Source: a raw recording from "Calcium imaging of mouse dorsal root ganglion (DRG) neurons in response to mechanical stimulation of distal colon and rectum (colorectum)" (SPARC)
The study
The authors image DRG still connected ex vivo to the distal colon and rectum (colorectum), stimulating the colorectum mechanically and then chemically, to characterise the sensitivity of its sensory neurons and map where they lie.

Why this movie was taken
It is one of many recordings across ganglia, mice and stimuli, not chosen for what it shows. It films the T13 ganglion of a 15.7-week female, saline group. VGLUT2 sensory neurons express GCaMP6f (brighter when calcium rises); only a small share of a ganglion's neurons serve the colon. The stimulus, read from the file name, is mucosal shear: fluid flow along the colorectal lining (20-30 ml/min in the record). Onset times are not recorded. Top: widefield fluorescence, reduced in size. Bottom: the same field aligned, showing each spot's rise over baseline relative to its surroundings (black none, white 4%), lightly smoothed in space and time. It hides field-wide changes; movement, focus shifts or debris can light it up, and rings or crescents are probably dust. One frame in 12 of 2100 was kept, so brief events can be missed: 175 frames, given as 0 to 34.8 s, though the record's frame rate and pixel size do not fit this file. Scale unknown.

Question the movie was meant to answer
Do any neurons in this ganglion change their calcium signal during the recording with mucosal shear, and if so, where and when?

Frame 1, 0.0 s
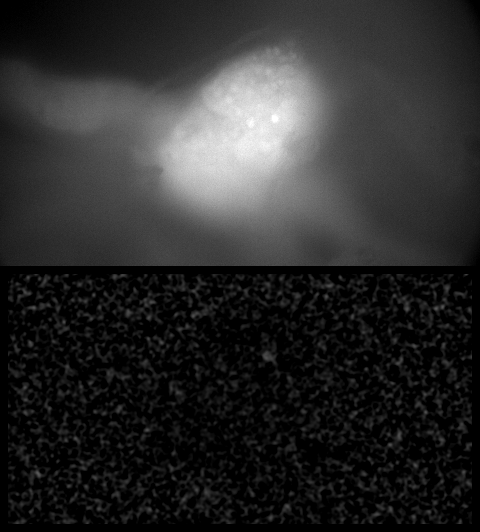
The T13 ganglion holds the cell bodies of sensory neurons, each sending one axon branch to the periphery and another to the spinal cord. A small share of them innervate the colorectum. When fluid shears the mucosa, mechanically sensitive endings there can depolarise, probably through mechanically gated channels or signals from epithelial cells, and fire. Spikes reaching the ganglion can invade the soma and open voltage-gated calcium channels. GCaMP6f in VGLUT2 neurons then brightens, usually rising quickly and fading over a second or so, so the recording asks which somata are reached by shear-evoked firing.

At the start the ganglion looks mostly quiet. Its body glows with pooled GCaMP6f fluorescence from many neurons, including out-of-focus ones, while the attached nerve or root is dimmer. Individual round somata resolve mainly at one end, and two near the middle stand out. Their brightness could mean high resting calcium, more indicator or poor health, and neither exceeds its baseline in the change map. One faint, soma-sized spot does, in the ganglion between those two cells and the end with resolved somata. It may be a neuron with slightly raised calcium, but it barely clears the noise, and whether shear has begun is unknown.

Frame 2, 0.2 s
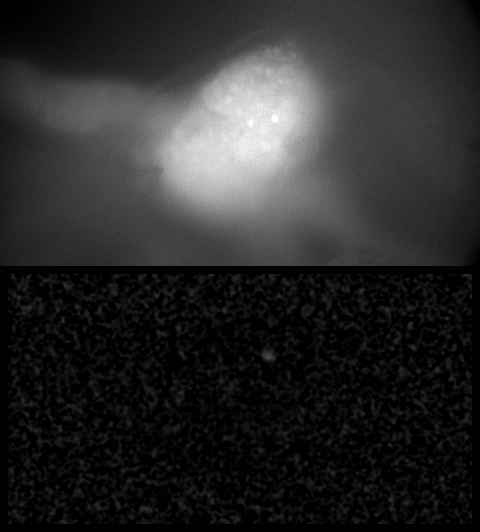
One neuron probably holds a slightly raised calcium level while the rest of the ganglion stays quiet. The faint spot noted at the start persists in the same place, between the two bright somata and the end with resolved cells. It is now compact, soma-sized and clearer of the background, which strengthens the earlier tentative reading. Much of that clarity comes from the surrounding noise falling, so it does not show that calcium is climbing.

A soma can stay bright this long after a few spikes because GCaMP6f releases calcium more slowly than the spikes themselves last, or because firing continues. The signal was already there in the first frame, so it may be spontaneous activity or the tail of an earlier response, and cannot be tied to shear. Somata at the resolved end look slightly sharper, so a small focus shift could also contribute. The two bright cells still show no rise of their own.

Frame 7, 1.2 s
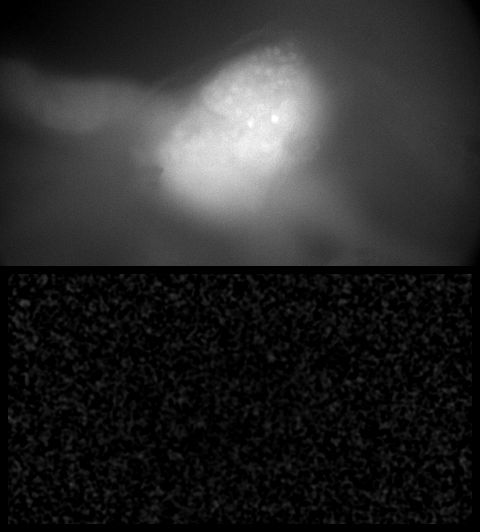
The one active neuron loses about half of its excess calcium signal within a second, then levels off, and no other cell clearly takes over. Its soma-sized signal weakens from 0.2 s and is only a faint dot by about 0.8 s. At 1.2 s it still stands slightly above the noise, so a return to true resting calcium is not shown. Firing has probably slowed, letting calcium pumps and exchangers, with help from mitochondria and the endoplasmic reticulum, clear calcium faster than it enters while GCaMP6f releases what it had bound. A slower discharge could hold the remainder.

Fading over about a second fits this indicator: in mouse DRG somata, GCaMP6f usually returns to baseline 1-2 s after a spike (PMC6513768). The ganglion barely moves and neighbouring somata stay as sharp, so focus drift is an unlikely cause. Because the rise was not filmed, its trigger remains unknown. The two bright cells and the somata at the resolved end show no rise, so nothing here indicates a shear response yet.

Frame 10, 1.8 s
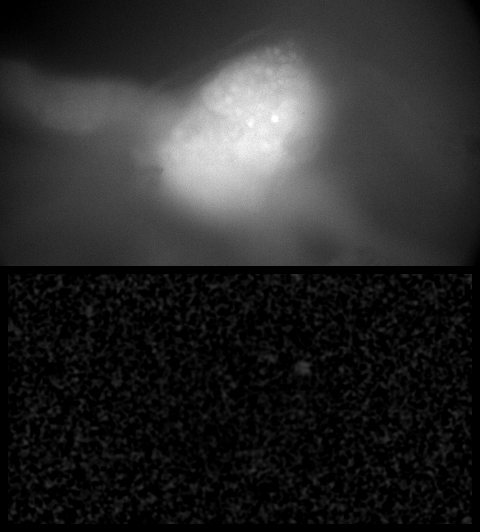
A second neuron is probably starting a calcium rise. It lies in the ganglion near its margin, beyond the brighter of the two bright somata. Its soma-sized signal barely appears at 1.6 s and is clear at 1.8 s, although it is still only around 1% above baseline. This is the first increase whose start is filmed. Spikes arriving from the periphery, or arising in the soma itself, could open calcium channels and load GCaMP6f in this way. Its patch is about half as wide again as the first neuron's and has no sharp outline, so the soma may be large or lie deep, with overlying fluorescence diluting its signal.

The first neuron keeps a very faint patch, which could be residual calcium or continued weak firing. Neighbouring somata stay as sharp and the ganglion barely moves, so a focus shift is unlikely to have made the new spot. Without a known shear onset, one small rise could equally be spontaneous.

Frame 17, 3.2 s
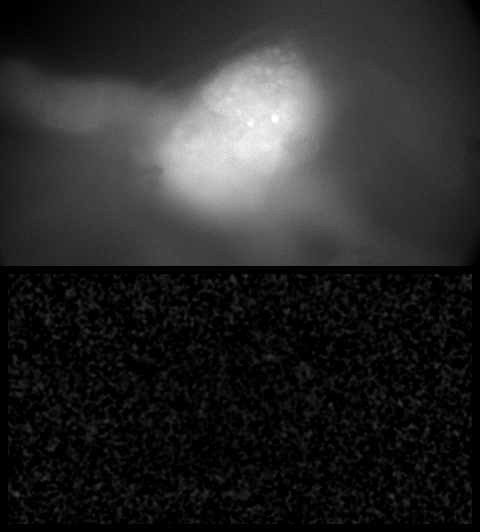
The second neuron reaches the peak of a small calcium transient and is now well into its decline. Its signal peaks at about 2.0-2.2 s, falls to half by about 3.0 s and is near 40% of its peak at 3.2 s. A rise over a few tenths of a second and a half-decay of about a second fit a single spike or brief burst, followed by calcium clearance and release from GCaMP6f. In mouse DRG, one spike usually lifts GCaMP6f by over 3% and the signal clears in 1-2 s (PMC6513768). The smaller rise here would fit a soma whose signal is diluted by out-of-focus glow.

The first neuron's patch remains visible throughout and looks a little stronger around 2.8 s, while the second is already declining. That change is within the noise, so it is weak evidence for fresh firing, but the two sites clearly do not rise and fall together.

The ganglion moves very little and its resolved somata keep their sharpness, so a focus shift is a poor explanation for a rise and decay confined to one soma. No wider group joins in, so the event could be spontaneous and cannot be assigned to shear.

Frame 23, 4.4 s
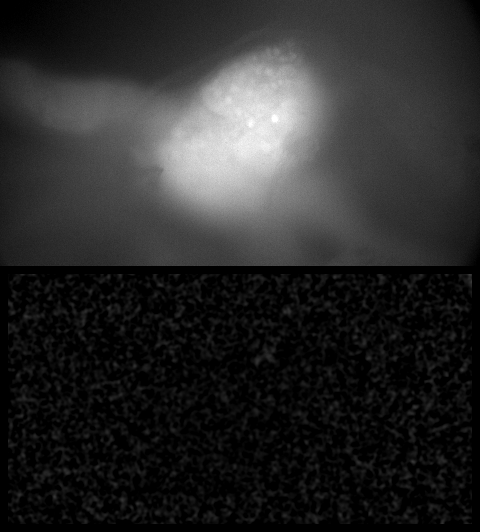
The second neuron finishes clearing its calcium while the first stays weakly raised. The second neuron's remaining signal lingers until about 3.8 s and is lost in the noise at 4.0 s, about two seconds after its peak, with no second burst.

The first neuron's faint patch is clearer around 3.6-3.8 s, weaker at 4.0-4.2 s, and visible again now as a loose, irregular patch rather than a compact soma. These changes barely exceed the noise. A few spikes could keep adding this little calcium as pumps and exchangers clear it. The ganglion hardly moves during these frames, so movement is not needed to explain the patch.

The two bright somata and the resolved cells show no clear rise. Either shear has not begun, or it is not driving detectable firing in most of the neurons in view.

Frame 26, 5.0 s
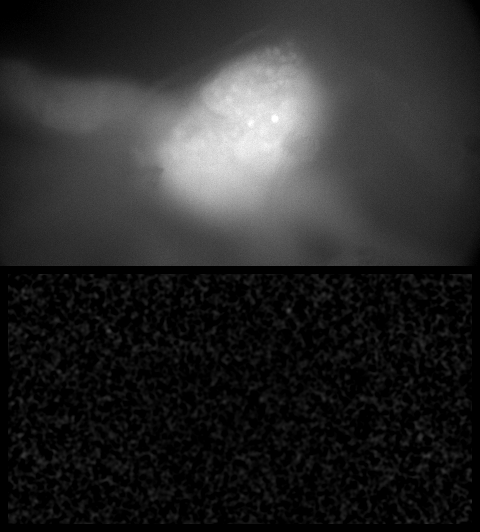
A third neuron may be starting a small calcium rise, this time among the resolved somata at the ganglion's tip. A very faint patch is already there at 4.4-4.6 s, and by 4.8-5.0 s it becomes a compact dot about as wide as one of those cells, though still only about 1% above baseline or less. A few spikes invading this soma could open enough calcium channels to produce it. However, sharp-edged, closely packed cells are where a slight shift in focus or position most easily mimics a rise, so only a continued climb or a smooth decay would make firing convincing.

The first neuron's loose patch lasts until about 4.6 s and is almost lost by 4.8 s, with no sustained activity following it. The second neuron and the two bright somata show no rise. Weak, scattered changes like these do not yet look like several neurons being driven together by shear.

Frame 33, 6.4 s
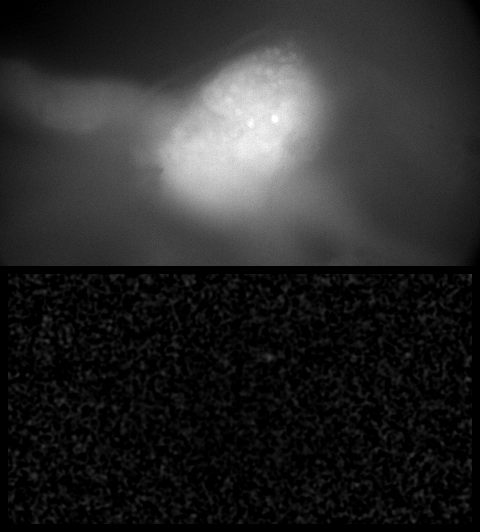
The first neuron's calcium signal strengthens again after a dip, while the rest of the ganglion stays near rest. Its patch is hard to see around 5 s, is visible by 6.0 s between the two bright somata and the resolved end, and persists through 6.4 s. Its return to the same soma-sized place fits one neuron whose firing slowed and picked up again, each spike letting in a little calcium before it is cleared. The patch is slightly irregular and only around 1% above baseline, so the size of the dip is uncertain.

The possible third neuron at the tip does not keep climbing. Its dot fades at 5.2 s and is lost at 5.4 s, just as the whole ganglion settles sideways by a tiny fraction of a soma. It sits among sharp-edged cells, where such a shift can remove a false signal, and it shows no slow GCaMP6f decay, so that reading now looks doubtful. The two bright somata keep their shape, so the movement is slight. Activity at one site, already present at the start, looks more spontaneous than shear-driven, though the unknown onset leaves this open.

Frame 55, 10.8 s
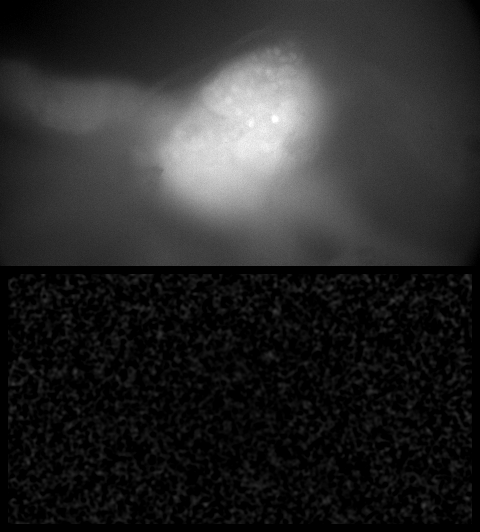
The first neuron holds a slightly raised calcium level through this whole interval, while the rest of the ganglion stays quiet. Its signal is a loose patch at 6.4-7.8 s, tightens into a compact, soma-sized dot at about 8.6 s and is fainter but still present at 10.0-10.8 s. These differences are close to the noise, so the signal is better read as an uneven plateau than as separate bursts.

A single small burst should have faded sooner. In mouse DRG somata, GCaMP6f clears in 1-2 s, and its baseline starts to build up when spikes come faster than about one every two seconds (PMC6513768). The neuron therefore probably keeps firing at a low rate, topping up calcium as pumps and exchangers remove it.

The ganglion stays steady and the two bright somata keep their shape, so tissue movement is an unlikely source. The second neuron, the tip somata and the two bright cells show no clear transient. One persistently active cell, with no recruitment of others, gives no sign of a shear response.

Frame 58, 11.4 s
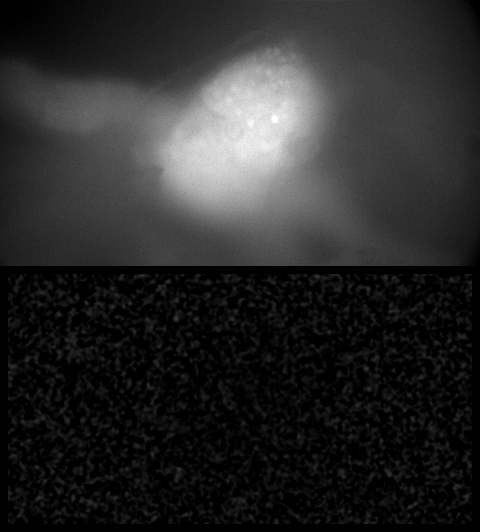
The first neuron's calcium signal dips into the noise, but this is too small and short to show that its firing has ended. Its faint soma-sized patch is present at 11.0 s, weakens by 11.2 s and is hard to see at 11.4 s. Its brightness relative to surrounding tissue, averaged over a second, is about what it was just before. A neuron firing at a low, irregular rate would produce such dips whenever a gap between spikes lets pumps and exchangers gain ground, and noise alone could also do so.

The ganglion does not move measurably and its resolved somata are as sharp as before, so the dip needs no change of focus. The attached nerve or root shows nothing above its usual background, so there is no sign of axonal calcium.

The second neuron, the tip somata and the two bright cells show no rise. There is still no detectable recruitment that could be assigned to shear.

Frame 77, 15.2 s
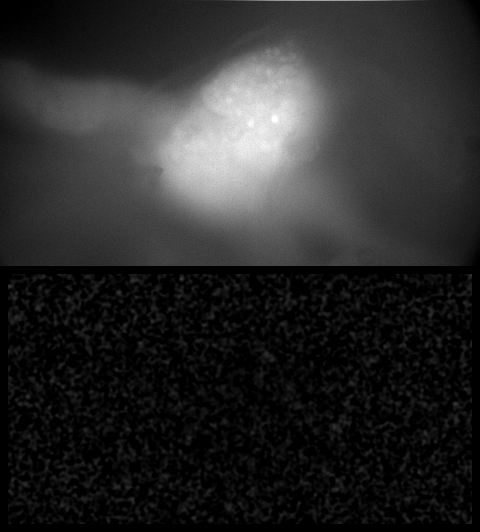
The first neuron goes on holding a slightly raised calcium level, and the rest of the ganglion stays at rest. Its soma-sized patch is weak at 11.4-12.0 s, plain at 12.6 s between the two bright somata and the resolved end, compact and clearest at about 13.6-14.4 s, hard to distinguish at 14.6-15.0 s and visible again at 15.2 s. Averaged over each second, the signal hardly changes, so these swings are mostly noise over a plateau. The cell probably keeps spiking slowly enough that little calcium builds up, but often enough that it does not clear.

The patch is confined to one soma and stays at the same place while the ganglion keeps still and the neighbouring somata keep their sharpness and shape. This favours calcium over movement of a fixed structure. No other soma is recruited, so a shear response remains undetected.

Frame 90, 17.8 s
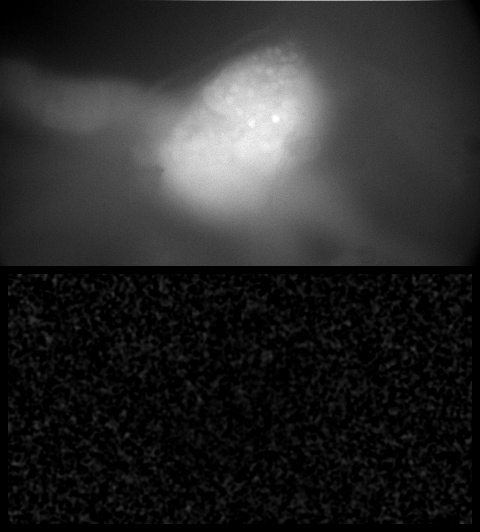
The first neuron still carries a weak calcium signal as the whole ganglion begins to slide sideways. Its patch is slightly clearer at 15.6-16.4 s, weak at 17.0 s and faint but present at 17.8 s. From about 17.3 s all parts of the ganglion move together, by roughly a twelfth of this neuron's width so far. Movement of the colorectum or its nerve, a change in fluid flow or a disturbance of the chamber could pull the tissue this way, and nothing in the recording tells them apart.

The slide also creates false changes: short streaks appear beside fixed dark structures in the main body of the ganglion, with the form of displaced edges rather than somata. The first neuron's dip at this moment should therefore not be read as a change in firing.

The second neuron, the tip somata and the two bright cells show no transient. About halfway through the recording, no group of neurons has been visibly recruited, either because shear is not driving these cells or because it has not begun.

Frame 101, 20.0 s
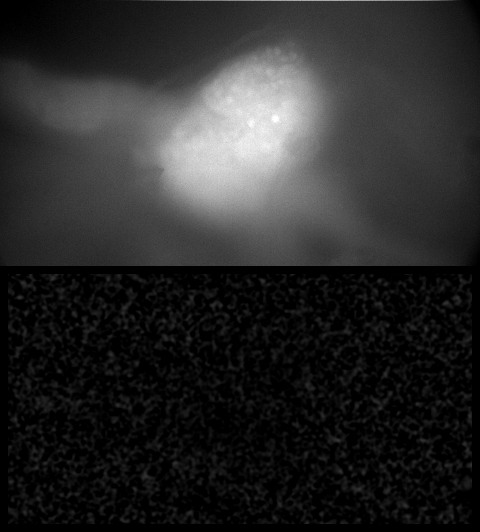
The first neuron's long-held calcium signal begins to fall, and no other neuron takes over. Its patch is still present at 18.2-19.2 s, about as strong as it was over the preceding seconds, then drops sharply at 19.6 s and is gone from the change map by 20.0 s. The decline starts at about 19.4 s and proceeds over roughly a second, the pace expected if firing stops or slows and pumps and exchangers clear calcium as GCaMP6f releases it.

The ganglion's sideways slide peaks at 18.2 s, at about a seventh of this neuron's width, and mostly recovers by 19.4 s, leaving a small lasting offset. The signal survives the largest displacement and falls only once the tissue has steadied, so movement is unlikely to be the direct cause. The disturbance could still have altered the cell's firing, or the two could be unrelated.

A faint haze at the far end of the nerve or root at 18.6-18.8 s coincides with the slide and fades as it settles, so movement is a better explanation than axonal calcium. The second neuron and the two bright somata show no rise, so there is still no sign of shear-driven recruitment.

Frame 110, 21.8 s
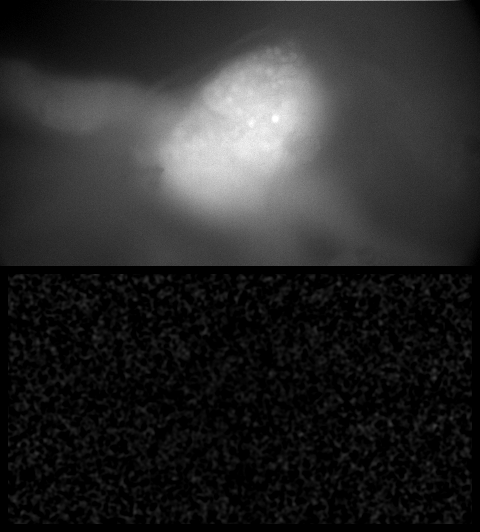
The first neuron's calcium keeps falling, to its lowest level so far. Its soma dims by about a further half percent relative to surrounding tissue between 20.0 and 21.8 s, ending a little over 1% below the level it held before the fall. The change map shows only rises above baseline, so there it simply appears silent. The dimming is confined to one soma-sized spot, with no matching change at the neighbouring somata and little further movement of the ganglion.

So the signal held for the first nineteen seconds probably was calcium sustained by repeated spikes, and the present level is closer to this cell's resting state. In other work, blocking conduction in the nerve of inflamed mice likewise silenced spontaneously firing DRG neurons and revealed a lower true calcium baseline (PMC11017743). Why this cell should quieten now is not shown: ongoing discharge may have paused, or a peripheral drive may have ended.

The second neuron, the tip somata and the two bright cells remain quiet. No neuron in view is visibly recruited, so any shear response is either absent, undetectable or not yet begun.

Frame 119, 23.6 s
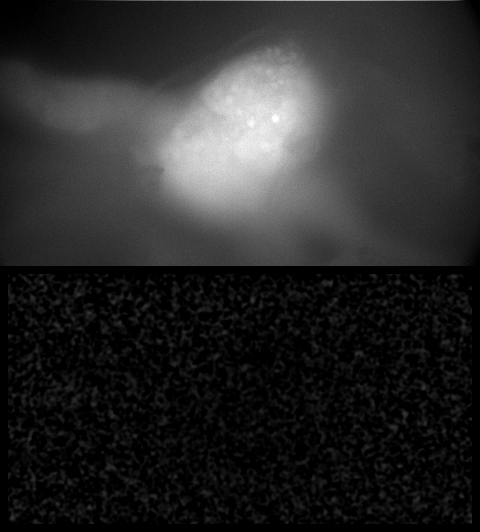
The ganglion is at its quietest: no soma rises clearly above its baseline between 21.8 and 23.6 s, and the first neuron reaches its minimum at about 22 s before edging up slightly. Its calcium has probably been cleared close to rest, with few or no spikes to refill it. The resolved somata are no sharper than before, so the quiet speaks only for cells in or near focus.

Such quiet would be plausible even if fluid is already flowing. In mouse colorectum, mucosal afferents make up only about 4% of mechanosensitive splanchnic fibres, the pathway feeding thoracolumbar ganglia such as T13, against about 25% in the pelvic pathway. Afferents responding to both stretch and mucosal stroking are described in the pelvic pathway only (PMC6288476). Most T13 neurons also serve other targets, such as skin and muscle. This ganglion may therefore contain few shear-sensitive cells, or none in the focal plane. Shear that has not yet begun would look the same.

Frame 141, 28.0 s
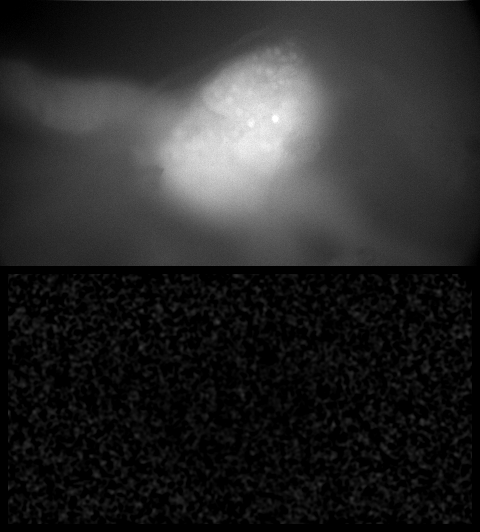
No new neuron becomes active between 23.6 and 28.0 s, and the first neuron stays low. Its calcium signal wavers just above the minimum reached at about 22 s, by amounts not much larger than the noise, and does not regain the level it held in the first part of the recording. Firing has probably stopped or become sparse, and occasional spikes could account for the wavering.

This low state has lasted about eight seconds, longer than any of the earlier dips. A transient like the second neuron's, which took about two seconds from start to clearance, should have been caught in this interval, although one or two spikes in a deep soma could still go undetected.

The tissue is nearly still and the resolved somata are essentially unchanged, so the quiet is not explained by loss of focus. The pattern so far, one cell discharging for many seconds and then stopping, with no visible recruitment of others, fits ongoing activity of that cell better than a shared response to shear.

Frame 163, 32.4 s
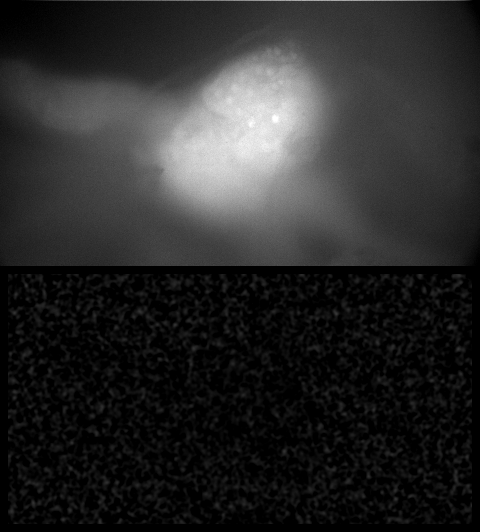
The first neuron partly recovers its calcium level, so it has not fallen permanently silent. At about 29.5-30 s its soma brightens by roughly half a percent relative to surrounding tissue and holds that level through 32.4 s, regaining around half of what it lost after 19.4 s. The change map barely shows this, because the cell only comes back to near the map's baseline, but the brightening lies on the same soma and nowhere else nearby. Renewed firing at a low rate would let in calcium in this way. The ganglion hardly moves at this point, so displacement is an unlikely cause, though a slow change of focus at that depth cannot be wholly excluded.

A cell that discharges, stops for about ten seconds and partly resumes behaves more like an irregular spontaneous firer than an afferent adapting to steady shear, although changes in flow could also pace it.

The two bright somata and the tip cells remain resolved and show no transient as large as the second neuron's. Recruitment of further neurons by shear is still not seen, and weak firing in deep cells could be missed.

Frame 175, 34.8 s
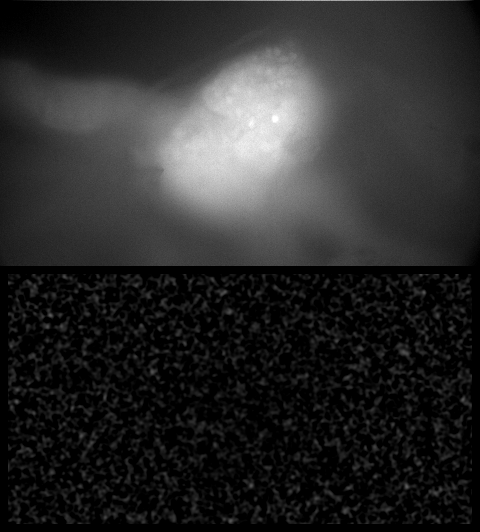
The ganglion ends the recording with no new neuron active and the first neuron at an intermediate calcium level. Its soma stays brighter than at its minimum near 22 s but below the level it held in the first nineteen seconds, perhaps sagging slightly, so it probably fires sparsely if at all. The stronger speckle in the last frame covers tissue and background alike, so it is noise, probably because time-smoothing has fewer frames to average at the end, and not calcium entering many cells.

Over the whole recording, two neurons changed their calcium. The second made one small transient, peaking at 2.0-2.2 s and cleared by about 4 s. The first held a raised, uneven level from the start, fell from about 19.4 s to a minimum near 22 s, and partly recovered at about 30 s. The third cell at the tip remains doubtful. No group of neurons was visibly recruited, and without an onset time neither change can be tied to shear. This fits a T13 ganglion with few shear-sensitive colorectal neurons in focus, but sparse firing in deep cells, or shear too weak to excite their endings, would look the same.

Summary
Sensory neurons in the T13 ganglion send axons to peripheral targets, including, for a small share, the colorectum. If shear excites endings there, spikes can travel to the soma and open calcium channels, and GCaMP6f brightens until pumps and exchangers clear the calcium.

The ganglion stayed mostly quiet, but two neurons changed. The first was already raised at 0 s, lost about half of that excess by 1.2 s, then held an uneven plateau until 19.4 s. It fell over about a second or two to a minimum near 22 s, over 1% below the plateau, and partly recovered at about 30 s. A second neuron near the margin made one small transient, starting by 1.6 s, peaking at 2.0-2.2 s and cleared by about 4 s. A doubtful third spot appeared among the tip somata at 4.8-5.0 s. Two persistently bright somata showed no transient. The whole ganglion slid sideways by up to a seventh of a soma at 17.3-19.4 s and settled with a small offset. The frame rate is uncertain, so these times and the inferred kinetics are provisional.

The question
Yes, two neurons changed their calcium, though no response to shear can be shown. The second lies near the ganglion margin, beyond the brighter of the two bright somata, and was active at about 1.6-3.8 s. The first lies between those somata and the resolved tip. Both changes were only about 1-2%, but each was confined to one soma and exceeded the fluctuation elsewhere in the ganglion. The first neuron's fall began after the slide had mostly settled. The frames at 2.0 s show the second neuron, and those at 19.2 and 20.0 s the first neuron's fall.

No group of neurons was visibly recruited. The first neuron was active from the first frame, and without an onset time neither change can be tied to shear. Nor does the quiet elsewhere show that shear is ineffective, because deep, weak or brief responses could be missed.

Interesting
1. The first neuron fired, probably repeatedly, for about 19 s, stopped and partly resumed. In mouse DRG, one GCaMP6f transient clears in 1-2 s (PMC6513768), so a plateau needs continued spiking. In a second shear recording of this ganglion, labelled as another layer, the same site was raised at the first frame and fell by about 10 s with no tissue slide. It also fluctuated in the recordings labelled as distension, although in one of these an adjacent cell could contribute. This favours ongoing activity over a response specific to shear. Mucosal afferents are generally silent at rest and answer stroking with a brief burst (PMC6288476), unlike this cell. Confidence is fairly high that it is calcium, moderate that it is spontaneous. Recordings without stimulation, and block of nerve conduction, would test this.

2. The ganglion's slide preceded the first neuron's fall by about two seconds. Gut movement, a change in flow or a chamber disturbance could have moved it, and the timing may be chance. Confidence in the movement is high and in any link low. Recording pump and pressure signals alongside the images would help.

3. The second neuron made one transient, fitting a spike or short burst, unrelated in time to the first. Confidence is high for a transient and low for its cause. A mucosal afferent could fire such a burst, but a spontaneous spike would look alike. Retrograde tracing from the colorectum and repeated, timed shear would separate them.

